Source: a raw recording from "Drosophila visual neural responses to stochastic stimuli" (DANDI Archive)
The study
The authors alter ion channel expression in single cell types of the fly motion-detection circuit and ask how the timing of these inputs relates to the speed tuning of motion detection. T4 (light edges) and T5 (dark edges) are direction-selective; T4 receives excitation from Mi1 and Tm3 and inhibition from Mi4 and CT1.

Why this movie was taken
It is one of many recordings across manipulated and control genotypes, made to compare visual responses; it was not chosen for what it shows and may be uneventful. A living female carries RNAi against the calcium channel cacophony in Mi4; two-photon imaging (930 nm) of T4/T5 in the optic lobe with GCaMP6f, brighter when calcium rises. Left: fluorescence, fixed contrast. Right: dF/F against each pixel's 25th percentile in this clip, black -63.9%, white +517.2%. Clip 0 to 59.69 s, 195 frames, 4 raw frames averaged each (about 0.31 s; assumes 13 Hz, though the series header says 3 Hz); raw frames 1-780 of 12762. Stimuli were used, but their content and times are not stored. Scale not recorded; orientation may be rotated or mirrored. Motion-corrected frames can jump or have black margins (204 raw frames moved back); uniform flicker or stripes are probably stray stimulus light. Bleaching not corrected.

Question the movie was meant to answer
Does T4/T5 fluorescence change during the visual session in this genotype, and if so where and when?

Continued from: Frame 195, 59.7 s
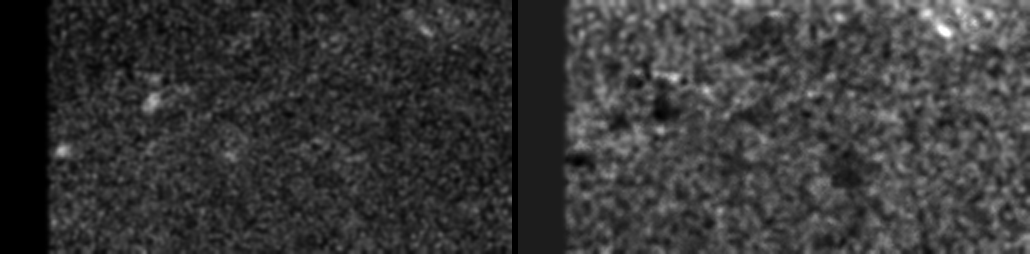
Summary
T4 and T5 compute motion direction. From other work, T4 receives Mi4 and CT1 synapses at the base of its dendrites (PMC5435463), while Mi4 is not among the reported T5 inputs (PMC6338461); cacophony knockdown should weaken Mi4's release. Here most T4/T5 processes held low calcium, interrupted by brief, local GCaMP6f rises. A diffuse glow without layers or columns, best read as stray display light, climbed at 8.6 to 13 s, held, fell at 21 to 27 s, climbed at 33 to 38 s, held, fell at 46 to 51 s and climbed again from 57 s. Such slow ramps fit light and dark edges crossing the screen. The main local rises came with these changes: from the neuropil edge inward at 11.1 to 13.5 s, along a bent neurite and then deeper at 24.3 to 25.5 s, in a branched core at 33.5 to 34.5 s, from the far side toward the edge at 45.5 to 47.1 s, and at the first edge site again at 59.7 s. One neurite was also bright at 0.3 s. Three compact sources gave no convincing calcium response; their dF/F flares mostly followed movement. The straight step at 18.5 s is missing image area, not light.

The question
Yes. T4/T5 fluorescence changes in this genotype, briefly and in small groups of processes, and the changes are very probably visually evoked. Three findings support this. Several sites respond again at a later edge: the edge site at 11.1 to 11.4 and 59.7 s with equal glow, two spots at 12.6 to 12.9 and 33.8 s, and one neurite at 24.3 and 46.8 s. The spread across the tissue reverses between the first and second cycles. Four other flies, two of this genotype and two genetic controls, show the same glow timetable, with waves at the same times and with the same reversal between cycles in most of them. The number of events in this clip alone is too small to prove the locking. Responses to rising light are probably T4 and those to falling light T5, but neither cell type nor layer can be identified directly. Focus changes may add to single events, especially at 24.3 s. Decay times depend on the uncertain frame rate. Mi4's effect cannot be judged: responses here are sparser than in the controls, but expression, plane and movement differ between flies.

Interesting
1. The activity seems to run inward during the first light and dark edges and outward during the second dark edge, so the edges probably reversed direction. High confidence in the reversal, since other flies show it too; moderate for the cause. The stored stimulus log would settle it.

2. Rising and falling light partly recruit different places: the spots at 12.6 s return only with light, the bent neurite only with darkening, and the deep core with both. These could be separate T4 and T5 terminals that meet in a shared layer. Low to moderate confidence, because edge direction also changed. Light and dark edges in every direction, with T4-only and T5-only drivers, would separate them.

3. The compact sources fade through the clip, the largest to about half. Bleaching or focus drift would explain this better than a slow calcium fall, since they do not follow the edges. Moderate confidence. Volume imaging, a spectral check for autofluorescence and a no-stimulus recording would separate these. Brain movement was about as large in dark, changing and bright periods, so it gives no sign that the fly struggled in response to the stimulus.

